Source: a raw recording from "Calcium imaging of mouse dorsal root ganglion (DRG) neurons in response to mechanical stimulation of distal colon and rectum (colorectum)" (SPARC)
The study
The authors remove mouse colorectum with spinal nerves and DRGs (T12 to S1) attached, keep them in 32–34°C Krebs solution, and image whole ganglia while stimulating the colorectum by distension, mucosal shear and then chemicals. The collection was made to characterize the sensitivity of colorectal afferents and locate their cell bodies across ganglia.

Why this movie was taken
It is one of many recordings, not selected for its content. It shows the L6 DRG of a male, 18.7 weeks, zymosan group (treatment not explained in the record). From the file name, the stimulus is probably graded colorectal distension (15 to 60 mmHg); onset times are not recorded. "Lyr2" may mean a second focal layer (unsure). VGLUT2 neurons express GCaMP6f (brighter when calcium rises); only a small share serve the colon. Widefield. Top: fluorescence as deposited, reduced in size. Bottom: same field, aligned, each spot's rise over baseline relative to its surroundings (black none, white 8%), lightly smoothed; it hides field-wide changes, and focus shifts, movement or debris can light it up. 175 frames, one kept in 12, so brief events can be missed. No time stamps (complete recordings last about 30 to 35 s); scale unknown.

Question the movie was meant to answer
Do any neurons in this ganglion change their calcium signal during the recording, and if so, which, where and when?

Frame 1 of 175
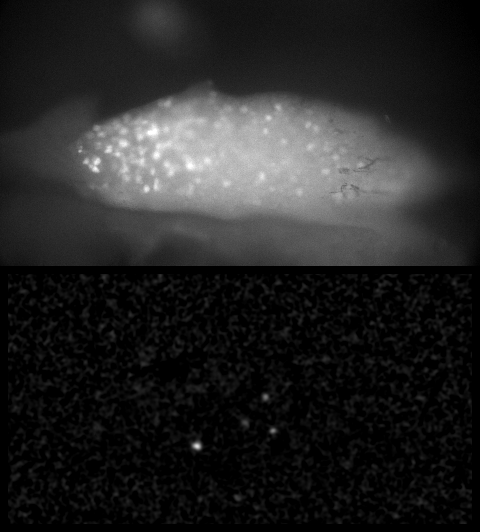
This is a whole L6 dorsal root ganglion, still connected through its spinal nerve to the colorectum. Its pseudounipolar neurons each send one axon branch to peripheral tissue and another toward the spinal cord. Distending the colon wall should open mechanosensitive channels in the endings of its afferents, and the resulting spikes can invade the soma, where voltage-gated channels admit calcium. GCaMP6f in VGLUT2 neurons reports that calcium. The experiment asks which somata respond to the probable distension; most L6 neurons serve other targets, so few should.

Many somata stand out at one end of the ganglion and fewer along the rest, but this resting brightness reflects reporter expression, depth and focus as well as calcium, so it does not identify active cells. Four small, soma-sized spots in the middle of the ganglion, beside the dense cluster, already sit above their own baseline, one strongly and three weakly. These neurons probably have raised calcium, either from ongoing firing or from a transient decaying after activity before the recording began. With stimulus onset unknown, I cannot call them colonic. The rest of the ganglion shows no distinct local rise, and the separateness of the spots argues against whole-tissue movement, although a local focus shift remains possible until later frames show their time course.

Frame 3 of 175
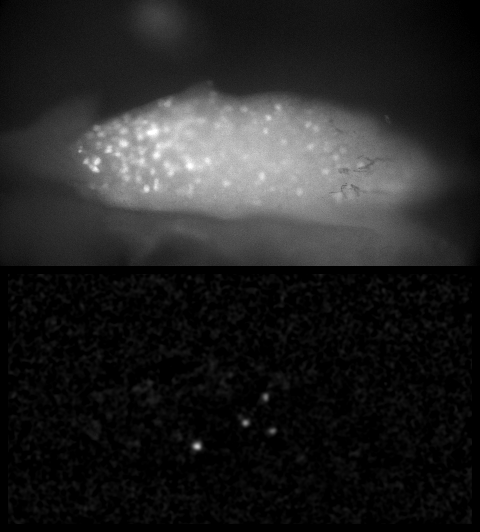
One neuron of the group of four is still taking up calcium. The innermost of the three weaker somata, the one nearest the strongly raised cell, brightens clearly by the next frame and holds that level, while its three companions stay raised with little change. For this neuron the rise argues against the earlier alternative of a transient only decaying from before the recording. More likely, spikes are opening voltage-gated calcium channels in its soma now.

If the recording lasts about 30 to 35 s, this interval is only about 0.4 s. GCaMP6f can report a rise that fast, but somatic calcium usually clears over seconds, so the steady signal in the other three cannot yet separate continued firing from slow decay. One cell rising while its neighbours hold also makes a shared focus shift less likely. The faint, diffuse patches over the dense cluster are too weak to count as responses, and whether distension drives the rise remains unknown.

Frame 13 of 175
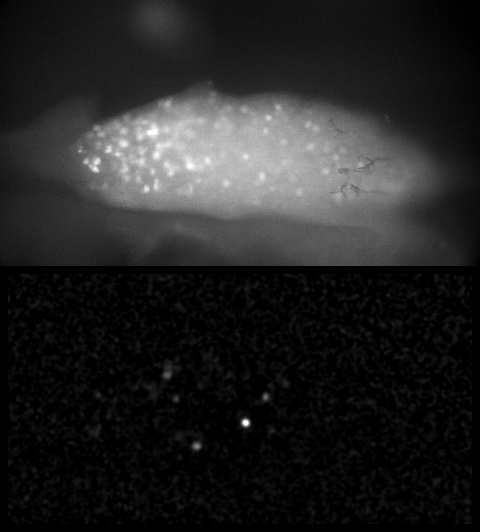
The innermost neuron of the group is now in a strong calcium transient, while two of its companions are recovering. Over roughly 2 s, its GCaMP6f signal climbs from modest to the 8% display limit, with the steepest gain between frames 6 and 8, and then stays there. The soma now also stands out in the raw fluorescence. Probably a burst of spikes is loading it with calcium faster than pumps and mitochondria can remove it; clipping at the limit could hide a further rise.

The formerly strongest neuron dims gradually and the weakest nearly reaches baseline, which favours calcium clearance after earlier activity. The fourth stays moderately raised. These opposite courses argue further against a shared focus shift.

From about frame 8, a soma-sized spot with a diffuse fringe emerges and strengthens in the dense cluster, with a fainter one nearby. They may be weakly active or deeper neurons, but local movement remains possible there. Nothing yet ties any cell to the colon.

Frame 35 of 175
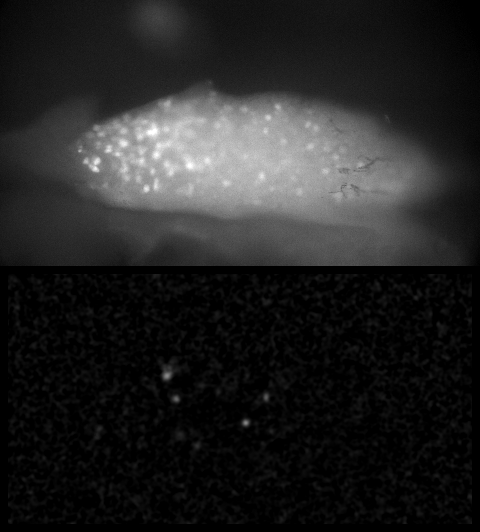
The innermost neuron of the group has passed its peak and is now clearing calcium. Its GCaMP6f signal stays at the display limit to about frame 20, falls most quickly through frame 28, then levels off at a moderate rise by frame 35, and the soma no longer stands out in raw fluorescence. If the recording lasts 30 to 35 s, that fall takes about 3 s. Firing has probably slowed or stopped, letting pumps and mitochondria outpace entry, though the late plateau could reflect some continued spiking. The formerly strongest neuron nears baseline, consistent with clearance, while the fourth stays weakly raised.

In the dense cluster, two compact somata strengthen until about frame 28, then roughly hold. Their fixed positions and gradual rise support low-rate activity, but the shifting fringe beside the brighter one could be out-of-focus cells or slight movement. The neurons are peaking at different times, which fits separate firing better than a shared focus shift, but cannot distinguish different distension thresholds from spontaneous activity.

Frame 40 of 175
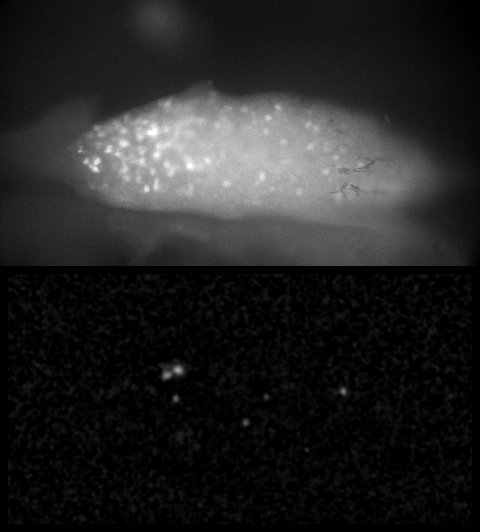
Three neurons begin calcium transients almost together, while the middle group keeps recovering. In the dense cluster, a soma right beside the brighter active one emerges at frames 36 to 37 and overtakes it by frame 40. A second, isolated soma toward the sparse end appears at frame 37 and reaches about 5 to 6% over its surroundings by frames 38 to 40. A third, in the middle of the ganglion nearer the cluster, jumps by about 4% at frame 36 and is back near baseline by frame 39, about 0.6 s later, as after one or a few spikes.

These onsets fall within about 0.4 s of each other, far apart in the ganglion, so a shared drive such as a distension step is likelier than chance. The whole ganglion also shifts abruptly at frame 36, as it might if the inflating colon tugs on its nerve. That shift could distort the fringed cluster pair and the isolated spot near dark strands, but it does not explain the third soma, whose signal decays while the tissue does not simply return.

The innermost neuron and the fourth dim further, consistent with clearance.

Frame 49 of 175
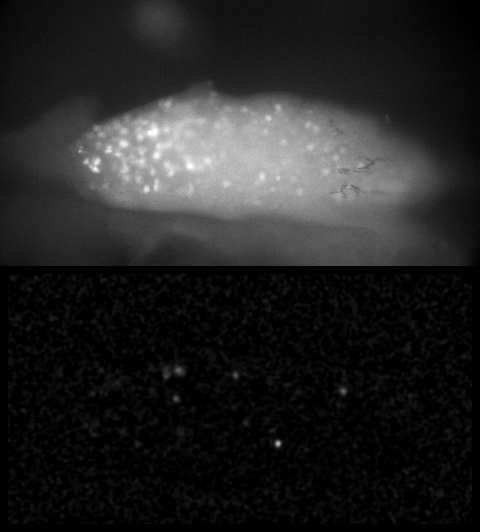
Another neuron in the middle of the ganglion, close to the recovering group, is now loading calcium. Its raw signal already begins to rise at about frame 39, which the rise map understates, passes 6% by frame 43 and reaches about 12.5% by frame 48. That build-up takes about 1.7 s if the recording lasts 30 to 35 s, too long for a single-spike step, so repeated spikes are probably adding calcium. It starts within about 0.6 s of the near-coincident onsets at frame 36, so it could share their drive, but it may equally be firing independently.

Between this cell and the dense cluster, the soma that fired briefly at frame 36 jumps again at frame 49, by about 5%. The same compact position twice makes it a probable neuron firing short bursts.

Meanwhile the adjacent pair in the cluster dims, the older member most, so clearance now exceeds entry in both. The soma beside them and the isolated sparse-end soma stay raised, which argues against a general focus shift. The innermost neuron nears baseline and the fourth is almost lost in the background.

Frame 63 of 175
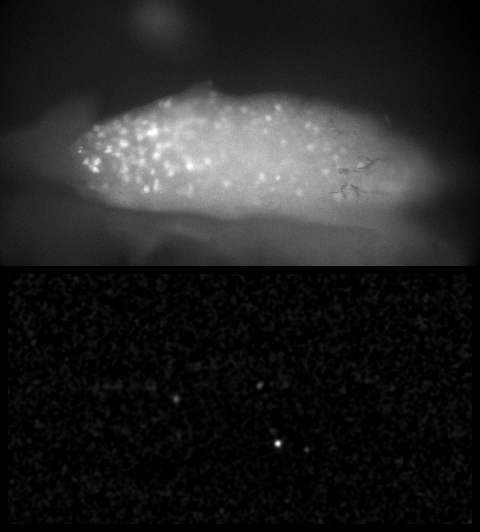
The strongly active neuron in the middle of the ganglion keeps its calcium high, while most cells that fired earlier clear theirs. Its raw signal reaches about 15% by frames 55 to 60 and barely falls by frame 63. A single spike's transient would be fading by then, so spikes probably keep arriving.

A soma touching it appears at frames 50 to 51, peaks near frame 55 and fades by frame 62. It sits where the weakest of the first four raised somata was, so that neuron has probably fired again; its separate course rules out simple scattered light. The briefly active soma nearer the cluster fires once more at frame 53, by about 6%, and decays over some 5 frames. With events at frames 36, 49 and 53 at one position, I now count it as a neuron firing short bursts.

The isolated soma toward the sparse end, raised steadily since frame 37, falls from frame 59 to baseline by frame 64. The tissue shifts abruptly at frame 61, so a common event, possibly release of the distension, may end its firing and move the ganglion; the shift alone could account for part of the loss. The cluster pair fades over the same period. A new mid-ganglion soma brightens from about frame 62.

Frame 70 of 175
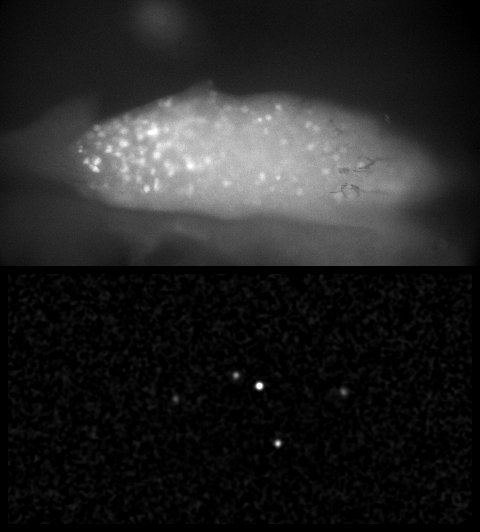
A new wave of firing begins here, loading one mid-ganglion neuron strongly and reactivating two that have fired before. The soma that began brightening at about frame 62 climbs continuously to about 18% by frame 69 and stands out in raw fluorescence too. A rise over roughly 1.3 s suggests a sustained burst adding calcium spike by spike rather than one abrupt volley.

Its neighbour on the cluster side is the briefly active neuron of frames 36, 49 and 53; it fires again from frame 66, peaks near 8% at frame 69 and is already declining. The sparse-end soma is the isolated one that switched off near frame 61; it switches back on at frames 68 to 70.

The same two cells thus turn on together again about 32 frames after their first joint onset, and the ganglion again shifts abruptly, at frames 67 to 68. If the recording lasts 30 to 35 s, that spacing is about 6 s. A second step of distension would explain the recurrence. The strongly loading neuron started earlier, between the two joint onsets, so nothing ties it to that step.

Meanwhile the previously dominant neuron dims slightly, and the cluster soma stays weakly raised.

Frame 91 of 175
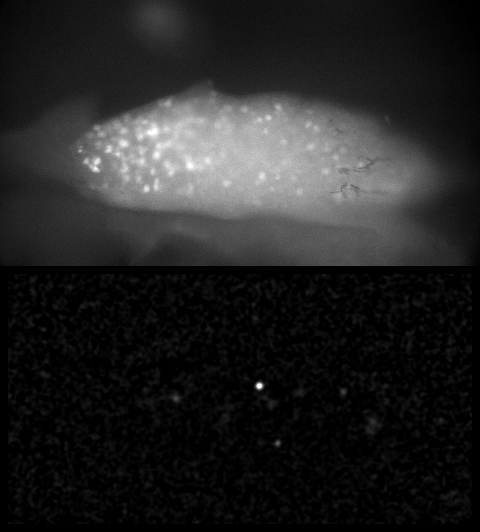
One neuron in the middle of the ganglion holds its calcium high while the others around it clear theirs at different rates. Its raw signal stays near 18% until about frame 84, then sags to about 14% by frame 91, a decline the clipped rise map hides. Spikes probably keep arriving, but more slowly than at first. Its brief companion is back at baseline by frame 75, about 1 s after its peak, which fits a short burst. The contrast could reflect sustained and rapidly adapting afferents, or independent firing.

The formerly dominant neuron dims to a little over half its peak, as expected when clearance outpaces entry. The sparse-end soma holds a plateau of about 5% to frame 83 and then weakens. In the cluster, the soma that appeared at frame 36 rises again at frames 71 to 78 and fades; its fixed position makes a second weak response likely, though movement may add to it. The lone cluster soma remains weakly raised.

Diffuse patches appear beside the sustained neuron and near the dark strands by frames 84 to 87. Their blurred shapes could mean deeper cells or slight movement, so I do not count them as responders.

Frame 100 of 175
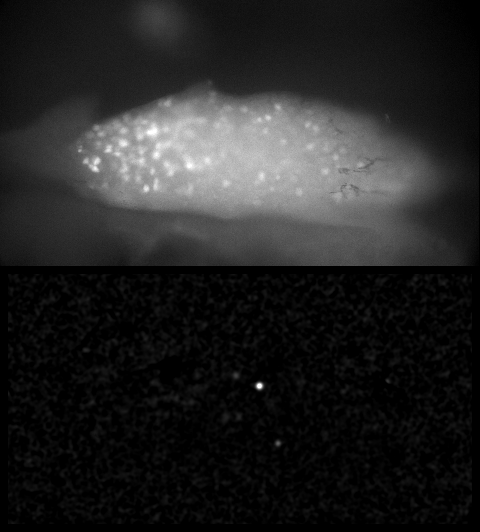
The ganglion's activity narrows to two mid-ganglion neurons, one strongly raised and one partly recovered. The sustained neuron holds near 14% over its surroundings, below its 18% peak but steady since frame 91. A few spikes would not normally keep GCaMP6f high that long, about 6 s since its rise if the recording lasts 30 to 35 s, so ongoing firing is likely. Colonic afferents can fire throughout a held distension, but a spontaneously active cell would look the same.

The formerly dominant neuron levels off at about 8%, still more than half its peak although the rise map shows it as faint. Sparse residual spikes or slow calcium clearance could hold it there.

The sparse-end soma is lost by frame 95, falling from frame 93 just as the ganglion shifts abruptly at frames 92 to 94. As at its first loss near frame 61, its firing may have stopped at the end of a common stimulus, though the shift may contribute. The cluster soma fades more slowly, almost gone by frame 99.

The briefly active neuron beside the sustained one, on its cluster side, starts to fire again at frame 100.

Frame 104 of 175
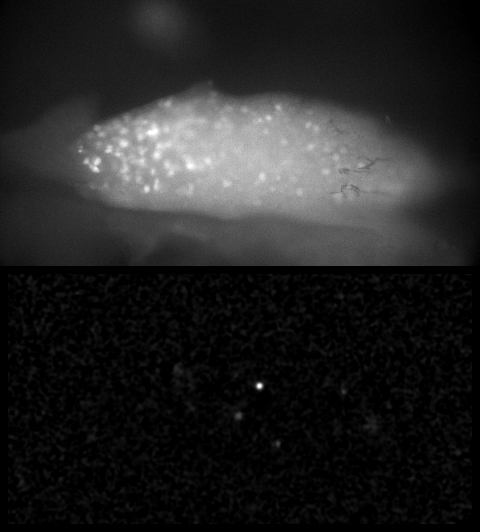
The two neurons that turned on together at frames 36 and 68 turn on together again, now at frames 100 to 101, while another, modest neuron begins to load calcium. The briefly active soma beside the sustained neuron reaches about 5% at frame 101 and is fading by frame 103. The sparse-end soma returns to about 3% over the same frames. The ganglion shifts abruptly at frames 99 to 101, as it did at both earlier joint onsets.

Three recurrences 32 frames apart, about 6 s if the recording lasts 30 to 35 s, point to a repeated external drive. Stepped distension is the likely one: in earlier work on this preparation, pressure was raised in 5-s steps (PMC6513768). Movement may add to the weak sparse-end signal, and a diffuse patch by the dark strands there is probably mostly movement. The brief soma's decay within about 0.6 s, by contrast, is what a few spikes leave behind.

Between the sustained and formerly dominant somata, on the cluster side, one of two barely raised spots strengthens from frame 100 to 103 and holds, probably loaded by a few spikes. The sustained neuron sags slightly, to about 12%.

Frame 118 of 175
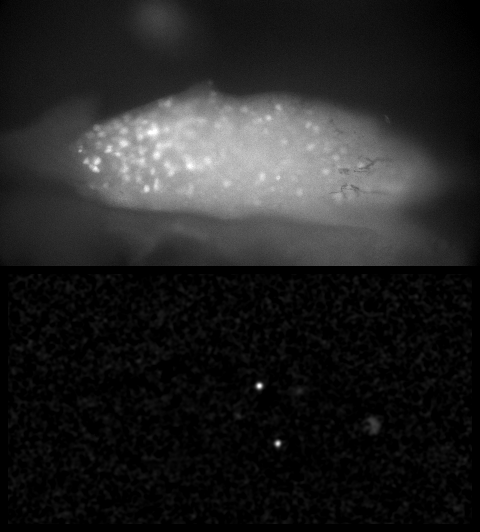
The formerly dominant neuron in the middle of the ganglion fires again. It had fallen to about 6 to 7% over its surroundings by frames 106 to 108, which the rise map shows as only a faint residue. Its raw signal then jumps to about 12% by frame 111 and climbs more slowly to about 14% by frame 118. A fresh spike burst, probably with spikes continuing after it, fits this better than calcium clearance does. This second transient begins about 12 to 14 s after the first, if the recording lasts 30 to 35 s. It starts some 9 frames after the joint onsets at frame 100, so a slow response to the same drive is possible, but intermittent spontaneous firing would look the same.

The modest neuron that appeared near frame 102 holds to about frame 109, then fades almost to background, as after a few spikes. The sustained neuron sinks gradually to about 10.5%, so clearance is slowly overtaking entry.

The sparse-end soma, weaker than in its earlier two episodes, fades by about frame 113, while the patch by the dark strands strengthens. The patch's broad, uneven shape suggests local movement or a deeper source rather than a confirmed responder.

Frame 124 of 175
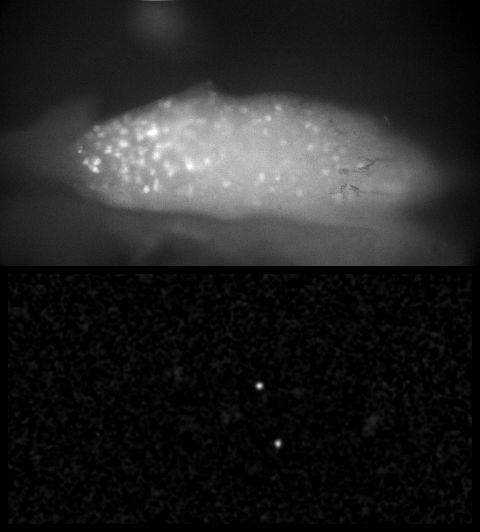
The ganglion's activity stays confined to two mid-ganglion neurons, but the long-active one is now losing its calcium load. Its raw signal falls to about 9% by frame 124, roughly half its peak, so its firing has probably slowed or stopped and pumps and mitochondria now lead. The neuron that fired again holds near 13 to 14%, dimming slightly by frame 124, probably because continued spikes roughly balance clearance. No new distinct soma is recruited, so whatever drove the second transient has not visibly brought in other neurons here.

The patch by the dark strands holds to about frame 121, then weakens, and a faint smudge between it and the refired neuron fades around the same time. Faint, diffuse patches appear near the cluster by frames 123 to 124, as the ganglion makes another abrupt shift at frame 124. These broad changes on both sides fit that shift better than firing, though deeper cells remain possible.

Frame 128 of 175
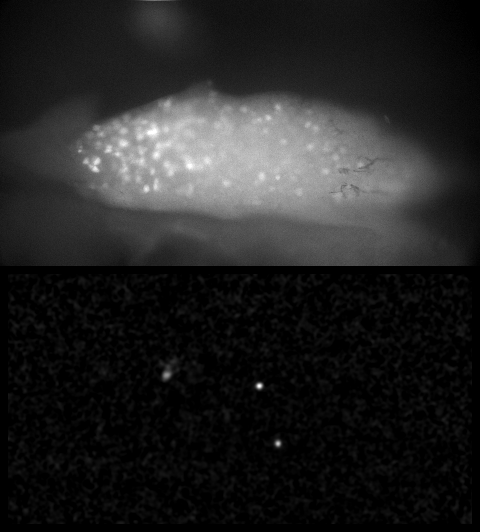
Two neurons load calcium again almost together: the long-active mid-ganglion cell and a soma in the dense cluster. The mid-ganglion cell reaches its lowest point since its rise, about 8.5%, at frames 126 to 127, then jumps to about 11.5% at frame 128. Slow decay cannot produce that step, so a fresh burst of spikes has probably begun.

The cluster soma appears at frame 125 and strengthens through frame 128. It lies at the position of the fringed cluster soma of the early frames, so the same neuron is probably active again. If the recording lasts 30 to 35 s, its build-up over about 0.8 s fits repeated spikes better than one abrupt burst. The diffuse fringe on one side grows with it and may be light from deeper neighbours. Both changes follow the abrupt tissue shift of frame 124 within 4 frames, so they could share a trigger; slight movement could also contribute to the fringed cluster spot, but the isolated mid-ganglion soma has no such fringe.

The other mid-ganglion neuron, the one that refired near frame 110, holds at about 12%, slightly below its frame 119 level.

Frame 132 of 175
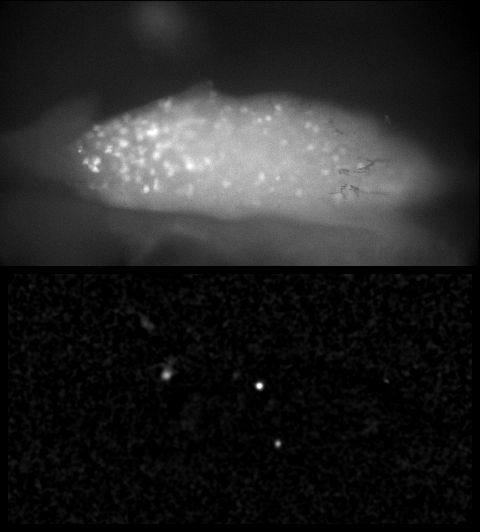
The two mid-ganglion neurons now move in opposite directions: the long-active one nearer the cluster completes a second rise, while the farther one slowly clears calcium. The nearer soma climbs from about 11.5% at frame 128 to about 14.5% at frame 130 and holds, so its fresh burst took roughly 0.6 s to load it. The farther neuron dims through frame 132. These opposite courses make a shared focus shift a poor explanation.

The cluster soma brightens a little to about frame 130, then roughly holds. Its fixed position while the fringe beside it changes shape supports a real, modestly active neuron, with calcium entry now nearly matching clearance. The fringe may be deeper cells or movement.

At frame 132 the briefly active neuron beside the brightest cell starts to fire again, exactly 32 frames after its last joint onset, and the ganglion shifts abruptly once more. A fourth step of the same repeated drive, probably distension, fits both.

Near the ganglion's edge, two smudges at frame 131 give way to one elongated patch at frame 132, a shifting shape that does not suit a firing soma.

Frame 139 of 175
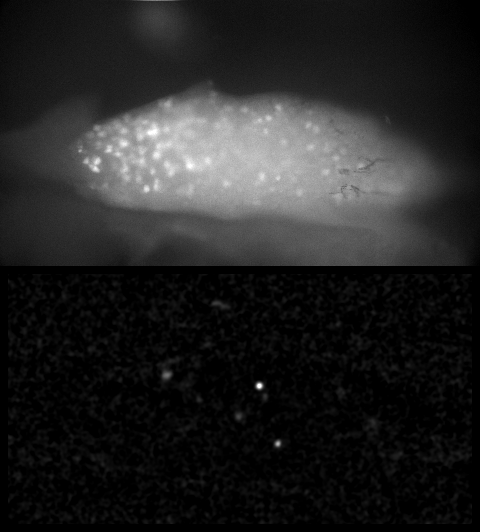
The two neurons that keep switching on together complete a fourth joint onset, while a modest neuron in the middle of the ganglion probably fires again. The brief neuron beside the brightest one peaks near 4% at frame 133 and is almost gone by frame 137; the sparse-end soma returns to about 2 to 3% at frames 133 to 136. Their onsets at about frames 36, 68, 100 and 132 match a stimulus applied in four equal steps, though the tissue shift at frames 132 to 134 may contribute to the weaker sparse-end signal.

Between the two leading neurons, on their cluster side, a soma-sized spot emerges around frames 134 to 135 and strengthens through frame 139. Its position matches the cell that was active near frame 104, and the slow, small rise again fits a few added spikes. The cluster soma fades gradually after about frame 134, so clearance now outpaces entry there.

The nearer leading neuron stays high. The farther one stops dimming and rises slightly, to about 13% at frame 139, so renewed sparse spiking may be balancing removal.

The elongated patch has moved along the ganglion's edge by frame 139, as drifting debris would.

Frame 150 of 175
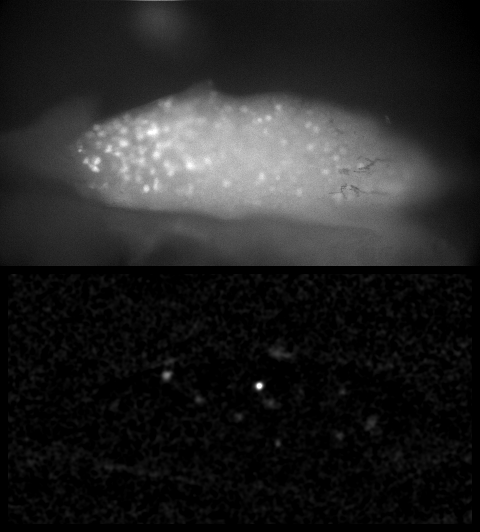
The leading neuron farther from the cluster is now clearing calcium, leaving the nearer one as the only soma at the display limit. The farther soma falls from about 12% at frame 140 to about 8% at frame 150, over about 2 s if the recording lasts 30 to 35 s; the rise map shows it as faint although more than half its load remains. Any renewed spiking near frame 139 was therefore brief. Its neighbour holds near 14%, so it probably keeps firing. The modest soma between them also fades after about frame 143.

The cluster soma stops fading and recovers to about 12% by frames 142 to 148, so low-rate spikes are probably offsetting removal.

The sparse-end soma stays weakly raised, with a brief high near frame 148, and faint spots appear between the cluster and the brightest neuron. A thin line along the ganglion's lower edge shows slight tissue movement, so the new spots remain unconfirmed. The edge patch shifts progressively inward, which fits drifting debris.

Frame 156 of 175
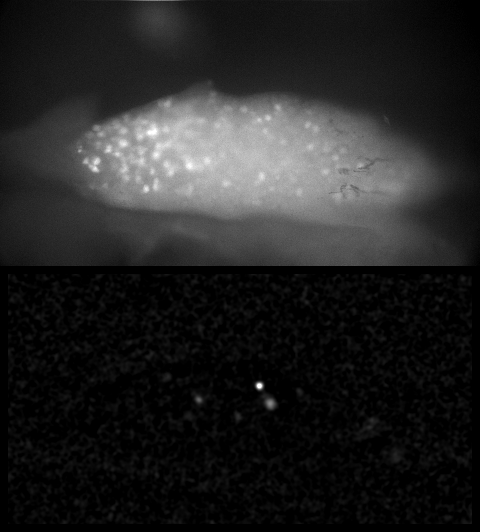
A neuron beside the brightest one is now probably loading calcium. Its soma emerges from a faint, uneven smudge at frame 150, brightens steadily to about frame 155 and then nearly levels off as a compact, moderate signal. A build-up over about 1 s, if the recording lasts 30 to 35 s, fits several spikes adding calcium better than one abrupt burst. The brightest neuron stays near 13 to 14% without visibly changing, so scattered light from it does not explain the rise.

The spot between it and the cluster strengthens to about frame 152 and holds, making a modestly active neuron more likely. The other former leading neuron keeps clearing; the rise map loses it soon after frame 152, but about 5% remains in the raw signal, a third of its peak, so recovery is incomplete.

The cluster soma falls to about half its recent level by frame 156, so its late recovery was brief. The edge patch and thin lines along the ganglion fade over the same frames, so settling tissue may have contributed to that loss as well as calcium clearance. Diffuse sparse-end patches remain unconfirmed.

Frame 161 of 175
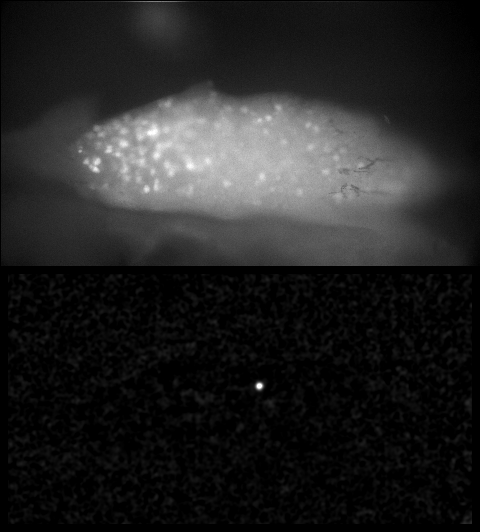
The ganglion's distinct activity narrows to one strongly raised neuron, which probably keeps firing while weaker signals around it disappear. Its raw signal holds near 14 to 15%. It has been high since its second rise at frames 128 to 130, about 5 to 6 s if the recording lasts 30 to 35 s, which is hard to explain without continued calcium entry.

The moderate soma beside it dims from frame 157 and is almost gone by frame 161, under 1 s. That is not too fast for GCaMP6f in these somata: in this preparation it resolves single spikes arriving at up to 4 Hz (PMC6513768), and a small load clears faster than a large one. The spot toward the cluster, the sparse-end signals and the cluster soma fade over the same frames.

The ganglion shifts abruptly at frames 156 to 161, about 25 frames after the joint onset at frame 132, and a faint band appears along its edge. Firing may have stopped together at the release of a fourth distension step, or the shift may have carried weak spots out of register; probably both contribute. The strong neuron's persistence shows that the shift does not explain its own signal.

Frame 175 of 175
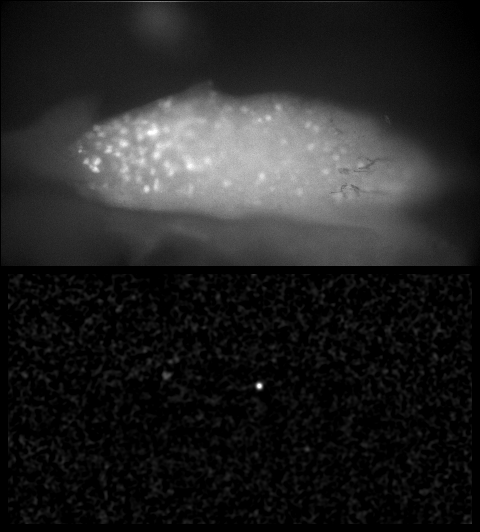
One neuron in the middle of the ganglion probably keeps firing to the end, while a modest signal returns in the dense cluster. The strong soma stays near 13 to 15%, and narrows slightly by frame 175, perhaps as clearance begins to exceed entry. The cluster spot, nearly absent at frame 160, strengthens until about frame 172 and then roughly holds. It is probably the fringed soma active earlier, loaded by a few spikes. The strong cell's steadiness argues against a large focus shift, but the spot's uneven outline leaves slight local movement possible. A faint soma-sized spot toward the sparse end, seen from frame 170, is too weak to confirm.

Over the recording, three mid-ganglion neurons show strong transients at scattered times, two of them rising twice, and none follows a regular schedule. Two weaker neurons instead turn on together at about frames 36, 68, 100 and 132. That pattern probably follows four steps of distension, which makes them the best candidates for colonic afferents. Without recorded pressure this remains an inference, and nothing here ties the strong cells to the colon.

